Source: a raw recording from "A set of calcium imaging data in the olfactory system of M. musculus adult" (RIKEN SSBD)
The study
In vivo two-photon GCaMP imaging of the adult mouse olfactory system (sensory neurons, their axon terminals in glomeruli, and mitral/tufted cells), comparing activity during nasal airflow and during odors at several dilutions.

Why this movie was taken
It is one trial of a series pairing two odors (benzaldehyde or valeraldehyde, 1:100) with periodic or continuous nasal airflow. From the file label, this trial is benzaldehyde with continuous airflow in place of sniff pulses; the odor itself may be pulsed. The cells are mitral/tufted cells of the olfactory bulb, probably their dendrites in glomeruli (inferred); GCaMP variant not recorded. Both panels show the same 509 x 24 µm strip, 0.66 µm per pixel. Top: fluorescence (gray). Bottom: dF/F against the mean of 47-52 s, with 4 µm blur; black no change, red +30%, yellow +80%, white +150% or more, blue -25%, cyan -50%. Excerpt of 47.0-68.8 s from a 76 s recording; 207 frames 0.106 s apart, each the mean of 3 scans. Stimulus times are not recorded; odor onset at about 54 s is inferred from other trials. No motion or bleaching correction; detector offset not subtracted.

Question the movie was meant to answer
Does calcium signal in different parts of the strip change around odor delivery under continuous airflow, and if so where, when and in which direction?

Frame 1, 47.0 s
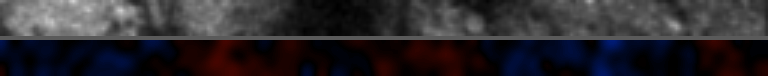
Mitral and tufted cells, the output neurons of the olfactory bulb, are resting here with only weak, uneven calcium activity before the inferred odor onset. Each normally sends a primary dendrite into one glomerulus, where sensory axons expressing a single receptor type release glutamate onto it. Periglomerular and short-axon cells inhibit this exchange locally and between glomeruli, so an odor can excite some outputs and suppress others. GCaMP reports the calcium that enters during synaptic drive and spiking, more slowly than the spikes themselves.

Sensory neurons also respond to air pressure, and sniffing normally delivers odor in rhythmic bursts. Continuous airflow removes that rhythm, so the trial tests what benzaldehyde does against a steady mechanical background.

The strip crosses several patches of textured GCaMP-labelled neuropil, probably dendritic tufts of separate glomeruli, with a wide dim gap that may be interglomerular tissue or a vessel. The brightest patch, at one end, need not be the most active, since expression and depth also set brightness. Neighbouring patches sit slightly above or below their own 47-52 s mean, mostly well under 30%. Such mixed deviations fit spontaneous or airflow-driven fluctuation, but noise could produce them too, and one frame cannot separate these.

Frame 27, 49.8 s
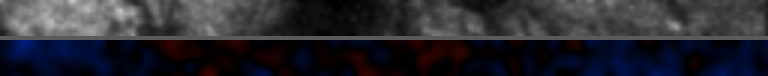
The mitral and tufted dendrites keep fluctuating around their resting calcium level, with no lasting rise or fall that would look like a response. The fluctuations seem organised by patch. The neuropil bordering the dim gap drops below its mean almost as a unit at 48.0 s while its neighbours barely change, is above it at 48.4 and 48.8 s, partly dips again at 49.3 s, and is mixed now. At 47.4 s the patch at the far end is raised beside a lowered neighbour.

Independent pixel noise would not readily fill a patch to its edges, so this weakens the noise explanation raised earlier. Mitral and tufted cells of one glomerulus are known to share sensory input and to be coupled electrically and by glutamate spillover, and external tufted cells burst spontaneously. Such shared drive, perhaps modulated by airflow or breathing, is probably at work here, though slight tissue movement in depth could contribute. An odor response must outlast these sub-second swings.

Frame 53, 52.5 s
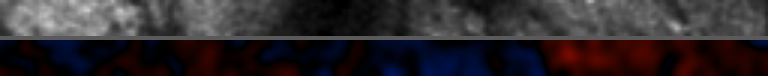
Mitral and tufted cells remain in their resting regime, but the broad patch just short of the far end has now risen almost as a unit. Its GCaMP signal averages about 7-8% above its mean at 52.4-52.5 s, more in places, after being near its mean at 52.1 s; the far-end patch beyond it rises only about 3%. A weaker rise in the broad patch, from 51.1 to 51.3 s, had gone by 51.6 s, so this one may also be brief, and it precedes the inferred odor onset.

The rise stops abruptly where the next patches toward the dim gap sit slightly below their means. That border supports separate glomeruli with their own drive, since tissue-wide movement would less readily give opposite signs. Synchronous tufted-cell bursting or airflow-driven sensory input probably lifts one. Lateral inhibition could lower the others, but a single moment of opposition does not show it.

Across the gap, the patch nearest the brightest one stayed mildly raised from 51.1 to 51.6 s, so glomeruli do not fluctuate in step. No regular rhythm runs through these resting swings, as expected if steady airflow has removed the sniff cycle.

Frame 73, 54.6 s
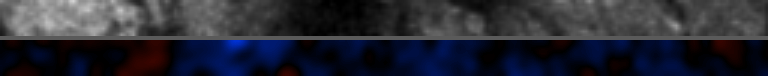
The mitral and tufted dendrites show no sustained odor response yet, although the inferred onset at about 54 s has passed. The broad patch's rise had gone by 52.6 s, after only about 0.2 s, and the far-end patch flickered to about 8% at 52.7 s, so these were spontaneous or airflow-driven swings.

The neuropil between the brightest patch and the dim gap now swings most. It falls almost as a unit to about 9% below its mean at 52.8 s, is near its mean at 53.1 s, rises to about 14% at 53.5 s and is about 5% low by 53.8 s. Its texture stays in register throughout, so shared bursting and pauses of its tufted cells are likelier than sideways movement; a small shift in depth cannot be ruled out.

By 54.6 s this patch is about 7% low again, the patch across the gap is 4-8% low from 54.1 s with brief relief at 54.5 s, and a small patch beyond it has been down to about 10% low. The brightest patch stays at its mean. This could be the start of odor-evoked lateral inhibition, but it is hardly larger than the dips before onset, so only persistence would support that.

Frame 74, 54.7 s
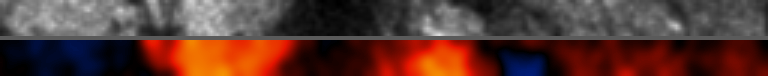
Mitral and tufted dendrites in at least two glomeruli now appear to be strongly driven together, the best candidate so far for the benzaldehyde response. Within about 0.1 s, the neuropil between the brightest patch and the dim gap goes from below its mean to roughly 50% above it, and a patch across the gap does much the same. Both brighten within their existing outlines and well beyond earlier swings, which favours calcium entry over tissue movement. So steep a rise suggests near-synchronous bursting, probably as glutamate from sensory axons recruits coupled tufted cells.

The far-end neuropil rises only weakly, while the brightest patch stays near or slightly below its mean, so the drive is glomerulus-selective, as expected from different receptor tuning. The lowered spot beside the second active patch could reflect lateral inhibition or slight movement.

The dip at 54.6 s did not persist, so it gives no support for early odor-evoked inhibition. Whether this rise lasts will help separate an odor response from a large spontaneous burst.

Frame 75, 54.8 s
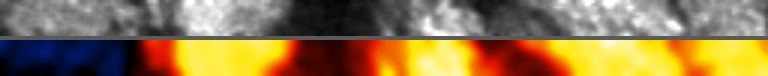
Odor-like drive has now recruited most of the strip's mitral and tufted dendrites. The two glomeruli that led roughly double their rise, from 40-46% to about 95-107% above their means, while the far-end neuropil jumps from about 10% to 90-100%. The earlier note took that weak rise for weaker tuning, but it was mainly a later start.

The lag is at most about 0.2 s, and three-scan averaging hides its exact length. Sensory neurons with different receptors may reach threshold at different times, or tufted cells in each glomerulus may join the burst at different times. A narrow, less activated seam divides the far-end response, probably a border between two glomeruli.

The brightest resting patch slips to about 6% below its mean, so selectivity now rests mainly on it. That is about as low as it went at rest, but it falls step by step as its neighbours rise, and the repeat benzaldehyde trial shows the same small dip at onset. Fast lateral inhibition reaching it before any excitation of its own is therefore plausible, though not shown. The lowered spot beside the second leading glomerulus has turned to about 15% above its mean, which argues against lasting inhibition there.

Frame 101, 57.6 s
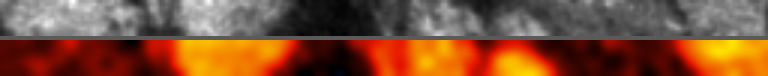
The mitral and tufted dendrites are now driven in a regular rhythm of one burst every 0.6 s, and four patches stay well above their means between bursts. The leader across the gap peaks at 55.0, 55.6, 56.2, 56.8 and 57.4 s, between about 115 and 135%, and falls to 40-65% in between; the other leader swings from about 40 to 100% in step. No such rhythm was present before onset, so benzaldehyde is probably arriving in pulses on the steady airflow, and the dendrites follow each one. The indicator is plainly fast enough to fall by half within 0.3 s.

The far-end glomerulus pulses with the leaders, reaching at least 150% in the first two cycles and only about 90% in the fifth, so it adapts most. Its neighbour is driven to about 136% by the first pulse, then falls to its mean by 55.8 s and pulses only weakly around it. Strongly adapting glutamate input, which is common at higher odor concentrations [PMC8059884], could explain this, as could periglomerular inhibition.

The formerly lowered spot climbs to about 80% by 55.2 s and then peaks about 0.25 s after the leaders in every cycle, so its late start is part of a fixed delay. The brightest patch follows with a similar delay, peaking near 19% and later 11-14%. Later-arriving sensory drive or recovery from inhibition could set these delays.

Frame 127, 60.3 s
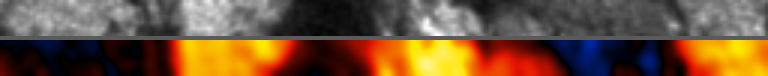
The responding mitral and tufted dendrites remain locked to the 0.6 s rhythm nearly 6 s after onset, so pulsed benzaldehyde probably still drives them. The leader across the gap peaks at 57.9, 58.6, 59.2 and 59.8 s and again now, at about 90-107%, with troughs of 35-40%. The other leader and the far-end glomerulus pulse with it, between roughly 30 and 85%. Peaks shrink only slowly, so most of the adaptation came in the first cycles.

The delayed responder keeps peaking about 0.25 s after the leaders, at 58.2, 58.8, 59.4 and 60.0 s, swinging between about 30 and 66%. The brightest patch runs at nearly the same delay, between its mean and about 13%. Their apparent opposition to the leaders is therefore a steady phase difference. The tissue moves by well under half a micrometre in this rhythm, far too little sideways to make such swings; each pulse simply recruits different glomeruli at different times, as inputs with different receptor latency or feedforward inhibition would allow.

The far-end glomerulus's neighbour also carries the rhythm weakly, from about 7% below its mean to 12% above, averaging near zero. Its dips are troughs of that cycle, so they give no evidence of odor-evoked suppression yet.

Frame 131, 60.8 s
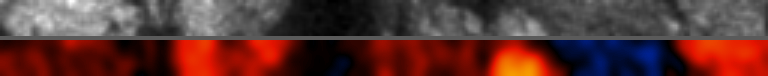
The early-leading mitral and tufted dendrites now pass through the downstroke of the last burst and keep falling, below the troughs of all earlier cycles. The leader across the gap peaks near 90% at 60.4 s and drops to about 13% by 60.8 s, where it had previously stopped at 35-40%. The other leader falls from about 70% to 25% and the far-end glomerulus from about 78% to 31%, both starting 0.1 s later.

The first part of this fall looks like that of every earlier cycle, so the indicator can follow it. Going through the usual floor means that the tonic drive between pulses is also fading, as expected if benzaldehyde delivery stops and sensory neurons repolarise; feedback inhibition may add to it.

The delayed responder instead rises from about 30% to 61% by 60.6-60.7 s, and the brightest patch reaches about 11%. Both are still answering the last pulse with their usual delay of about a quarter second, so they do not show that odor continues. The next upstroke of the leaders is due now, and its absence would mark the end of the pulse train.

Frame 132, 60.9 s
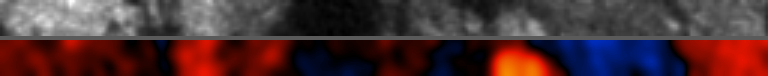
The odor-driven mitral and tufted dendrites miss their next burst: the leader across the gap, which climbed steeply at this point in each earlier cycle, is instead back at its mean. The pulsed drive has therefore probably ended. The other leader slips to about 15% and the far-end glomerulus to about 26%.

The non-responding neuropil beside the far-end glomerulus sinks to about 11% below its resting mean, from about 7% a step earlier. Its decrease fills most of the patch and goes below its troughs during the pulses, making suppression more plausible than before. Periglomerular or short-axon inhibition that outlasts fading excitation could do this, but so could reduced glutamate input: in other mouse bulbs, suppressed mitral and tufted calcium signals mostly went with suppressed glutamate release [PMC8059884].

The delayed responder has only begun to decline, to about 45-50%, as its later phase predicts, and the brightest patch stays near 11%. A single 0.1 s step cannot establish lasting inhibition, and a small movement in depth could still contribute.

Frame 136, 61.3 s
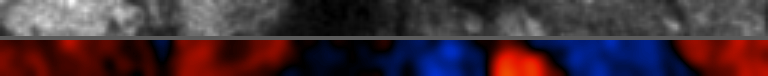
The strongly driven glomeruli are now returning toward rest, and the leader across the gap overshoots it. Its mitral and tufted dendrites go from their mean at 60.9 s to about 6% below it almost as a unit by 61.0 s, then deepen to about 12% low, as much as 17% in places. Feedback from periglomerular cells, or an after-hyperpolarization following about 6 s of firing, could silence tonic activity that was part of the baseline, since continuous airflow itself may drive these cells.

The non-responding neuropil beside the far-end glomerulus stays about 10-12% low throughout without deepening, so its decrease now outlasts a single step. The gap changes by no more than about 2% and the tissue texture stays in place, so ongoing movement is a weak explanation here, though a held offset in depth remains possible.

The delayed responder declines more slowly, from about 45% to 33%, while the other leader settles at 11-14% and the far-end glomerulus eases to about 18%. The brightest patch stays near 11%. Excitation is therefore fading wherever it was strong, at different rates, which fits the end of odor delivery better than adaptation, since the bursts stopped together.

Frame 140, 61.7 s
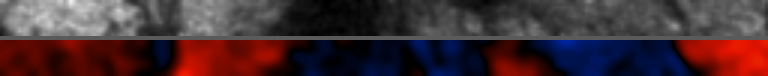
The mitral and tufted dendrites no longer decline together. The delayed responder keeps losing calcium signal, from about 33% above its mean to 15% by 61.5 s, then levels off near 12-16%. The far-end glomerulus dips to about 14% at 61.4 s, then climbs to about 27% by 61.7 s across most of its width, while the other leader holds near 17-21%. Some drive therefore remains or returns. This could be residual odor, airflow-driven input or spontaneous tufted-cell bursting; a climb of about 13 points matches the largest resting swings, but it starts from a raised level. Without a repeat of the 0.6 s cycle, it does not look like another odor pulse.

The leader across the gap stays about 14% low until 61.5 s, then eases to about 5% low, so its undershoot is relaxing, as transient feedback inhibition or after-hyperpolarization would allow. The far-end glomerulus's neighbour eases only from about 12% to 7% low, making its decrease more persistent than the leader's undershoot, though a held depth offset is still possible.

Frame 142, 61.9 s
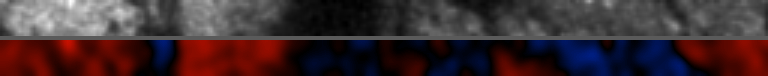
The far-end glomerulus's mitral and tufted dendrites lose their brief rebound, falling from about 27% above their mean at 61.7 s to 19% at 61.8 s and 12% by 61.9 s. The climb described in the last note therefore lasted only a few tenths of a second. A short synchronous tufted-cell burst on a fading response could do this, and the fall is no faster than those between odor pulses, so it needs no movement to explain it.

The leader across the gap finishes relaxing from its undershoot, going from about 5% low to its mean. That recovery, within about 1 s, fits transient feedback inhibition or after-hyperpolarization better than a held depth offset.

The far-end glomerulus's neighbour is patchier and about 6-8% low, so its decrease still outlasts the leader's. The other leader keeps a residual 15% and the delayed responder about 8%. The brightest patch has held steadily near 10-12% since the pulses stopped, above anything it reached at rest, so its late, weak response is leaving a small lasting elevation.

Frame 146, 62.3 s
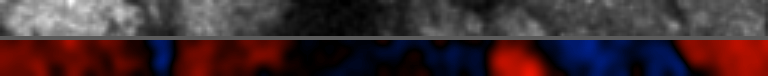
The mitral and tufted dendrites still receive intermittent excitation after the main response has faded. The far-end glomerulus rises again, from about 12% above its mean at 61.9 s to 21% by 62.1 s, and stays there. The delayed responder follows more slowly, from about 8% at 61.9 s to 18-23% by 62.3 s.

The last note took the earlier rebound for an isolated burst, but its return within half a second points to fluctuating residual drive. Lingering odor, airflow input or spontaneous tufted-cell bursting could each supply it; the changes are about the size of resting swings, on a level that is still raised. The two patches rise in the same few tenths of a second without sharing their time course, so these rises need not reflect mutual inhibition.

The neuropil between them stays about 6-8% low, keeping local suppression plausible. The leader across the gap dips about 5% at 62.1 s, then hovers just below its mean, while the other leader slips from about 16-18% to 10%.

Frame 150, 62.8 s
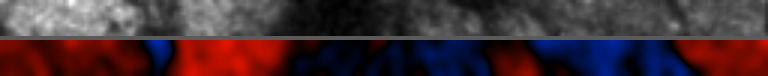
The glomeruli now receive residual excitation at different times. The leader beside the brightest patch stays near 10% above its mean until 62.6 s, then its mitral and tufted dendrites rise almost as a unit to about 23% by 62.8 s. Coupled tufted cells firing a short burst on weak odor or airflow drive could do this; the step is like its resting swings, though the level is now above their range, and it is far below the odor response.

The far-end glomerulus peaks near 27% at 62.5-62.6 s and eases to about 16%, while the delayed responder drops from about 20% to near its mean by 62.7 s and regains about 11%. Their joint rise in the last note therefore did not hold, and it gives little evidence of a common drive.

The far-end glomerulus's neighbour deepens slightly to about 11% low at 62.6-62.7 s, still continuously lowered. The leader across the gap drifts from its mean to about 5% low without a rebound, which is within its resting range.

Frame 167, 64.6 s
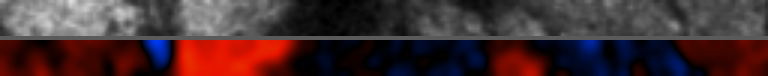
The mitral and tufted dendrites of the leader beside the brightest patch now hold a modest, lasting elevation, fluctuating between about 16 and 35% and averaging about 25% above their mean from 62.8 to 64.6 s across the whole glomerulus. The last note's short burst therefore looks more like fluctuating residual drive, from lingering odor, continuous airflow or ongoing tufted-cell bursting. The swings are irregular, without the 0.6 s beat of the odor period.

The narrow cleft beside it behaves separately. It rose with the odor and has since lost signal slowly and steadily, to about 12% below its mean, as cells with slower calcium handling or loss of tonic drive could do. The tissue has shifted sideways by less than a micrometre, too little to explain either change, though depth is not measured.

The far-end glomerulus reaches about 22-24% at 63.2-63.5 s, then falls to 8-9% by 64.5-64.6 s. The delayed responder fluctuates between about 5 and 21% without a trend. Residual activity is thus glomerulus-specific.

The leader across the gap returns to a mixture around its mean by 63.0 s and largely stays there, so its renewed dip was brief. The far-end glomerulus's neighbour remains 6-10% low until 64.5 s and is only about 4% low at 64.6 s, so its suppression may be easing.

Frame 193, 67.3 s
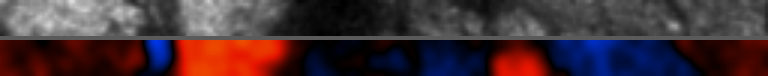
The mitral and tufted dendrites of the leader beside the brightest patch are gaining excitation over several seconds, in irregular bursts. The whole glomerulus peaks near 37% at 64.7 s and again at 65.8 s, sinks to about 22% by 66.7 s, then climbs to about 42% within 0.3 s and stays near 36-40%. The delayed responder also creeps up, from about 12% at 64.7 s to 25-30%. Each burst is quick enough for synchronous tufted-cell firing, while the slower rise beneath them could come from recovering airflow drive, lingering odor or slow tufted-cell depolarization. Slow drift in depth is a weaker rival, because tissue texture holds its place and nearby patches do not climb; bleaching would not raise signal.

The far-end glomerulus flares to about 15-20% several times up to 65.9 s and briefly at 66.7 s, then drops to about 7%, so the drive is not shared. Its neighbour deepens to about 11% low at 65.0 s and stays 6-11% low, so the easing suggested in the last note did not continue. The cleft loses a little more signal, to about 14% low. The leader across the gap hovers near or slightly below its mean.

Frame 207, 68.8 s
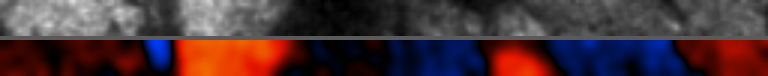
The mitral and tufted dendrites of the leader beside the brightest patch now hold their renewed excitation instead of climbing further. They stay about 33-41% above their mean, apart from a brief dip to about 27% at 68.1 s, and the delayed responder fluctuates between 20 and 34%. Sustained airflow or residual odor drive could hold them there. The repeat benzaldehyde trial shows the same late rise in the same two patches, which makes a chance drift in depth unlikely.

The far-end glomerulus rises from about 7% to 16% by 68.2 s and roughly holds it. This is no larger than its earlier flares, so it is probably fluctuating drive. Its neighbour stays about 5-11% low, consistent with lasting inhibition or lost tonic drive, while the leader across the gap flickers between slightly above its mean and 7% low.

Over the excerpt, the calcium signal rose strongly in several glomeruli at 54.7 s, pulsed ten times at 0.6 s intervals until about 60.4 s, and then fell, leaving a glomerulus-specific aftermath. Stimulus times and a no-odor trial are missing, so the link to benzaldehyde remains inferred, though the abrupt start and end of a machine-like rhythm fit pulsed odor well.

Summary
Mitral and tufted cell dendrites receive glutamate from sensory axons in glomeruli, while local interneurons can inhibit them; GCaMP reports the resulting calcium. I infer that the labelled patches are separate glomeruli. From 47 to 54.6 s they fluctuated patch by patch, by about 10% or less, with no regular rhythm. At 54.7 s two glomeruli flanking the dim gap rose 40-46% within 0.1 s; by 54.8 s they reached about 95-107% and the far-end neuropil had joined. The response was then a train of ten bursts, one every 0.6 s, riding on a sustained rise. The two leaders and the far-end glomerulus pulsed nearly together, while a delayed responder and the weakly driven brightest patch peaked about 0.25 s later in each cycle. The far-end glomerulus's neighbour answered mainly the first burst. The train ended after a last peak at 60.4 s. The leader across the gap then undershot its mean by up to 14% for about 1 s, while the other leader slowly rose again, to about 37%. Pulsed odor on steady airflow is the simplest source of the rhythm; sideways movement was below a micrometre, too small to cause it.

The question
The movie answers this largely for where, when and in which direction. Calcium signal rises in two glomeruli at 54.7 s, in most of the strip by 54.8 s, and pulses strongly in four patches until about 60.4 s. The brightest patch dips by about 6% at onset, then pulses weakly, and stays about 6-12% raised afterwards. The leader across the gap is back at its mean by 60.9 s while the delayed responder is still near 45%. The far-end glomerulus's neighbour is about 11% low at 60.9 s and still about 8% low at 68.8 s. A repeat benzaldehyde trial shows the same order, rhythm and delays, with a weaker late decrease in that neighbour. The rises and their timing are therefore secure as signal changes; small lasting decreases are less so, because depth shifts are not measured. Without stimulus times or blank trials, benzaldehyde cannot be strictly separated from a pulsed change in flow.

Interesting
1. Glomeruli keep fixed phases in the 0.6 s cycle. The delayed responder lags the leaders by about 0.25 s in its late start, in each burst and at the last peak. Receptor latency, sensory transit or feedforward inhibition could set this. My confidence is high for the lag, low for its cause. Faster imaging, an odor-concentration record and simultaneous axon-terminal imaging would test it.

2. The far-end glomerulus's neighbour goes from about 136% to its mean within 0.8 s, then carries only a weak rhythm, and is lowered once the pulses stop. Rapidly adapting glutamate input or inhibition could explain this; in other mouse bulbs suppressed mitral and tufted signals mostly matched reduced glutamate release [PMC8059884]. My confidence is high for the switch and low for inhibition. Glutamate imaging in the same glomerulus, then GABA receptor block, would help.

3. The aftermath depends on the glomerulus, and apparently on the odor. After benzaldehyde one leader climbs again and the other undershoots, in both continuous-airflow trials. In two valeraldehyde trials with continuous airflow the roles reverse: the first undershoots for seconds and the second stays about 35% raised. This argues against general drift in depth and for lingering odor, changed airflow sensitivity or lasting circuit effects. My confidence is moderate. Stopping the airflow after odor, a breathing record and more repeats would separate these.

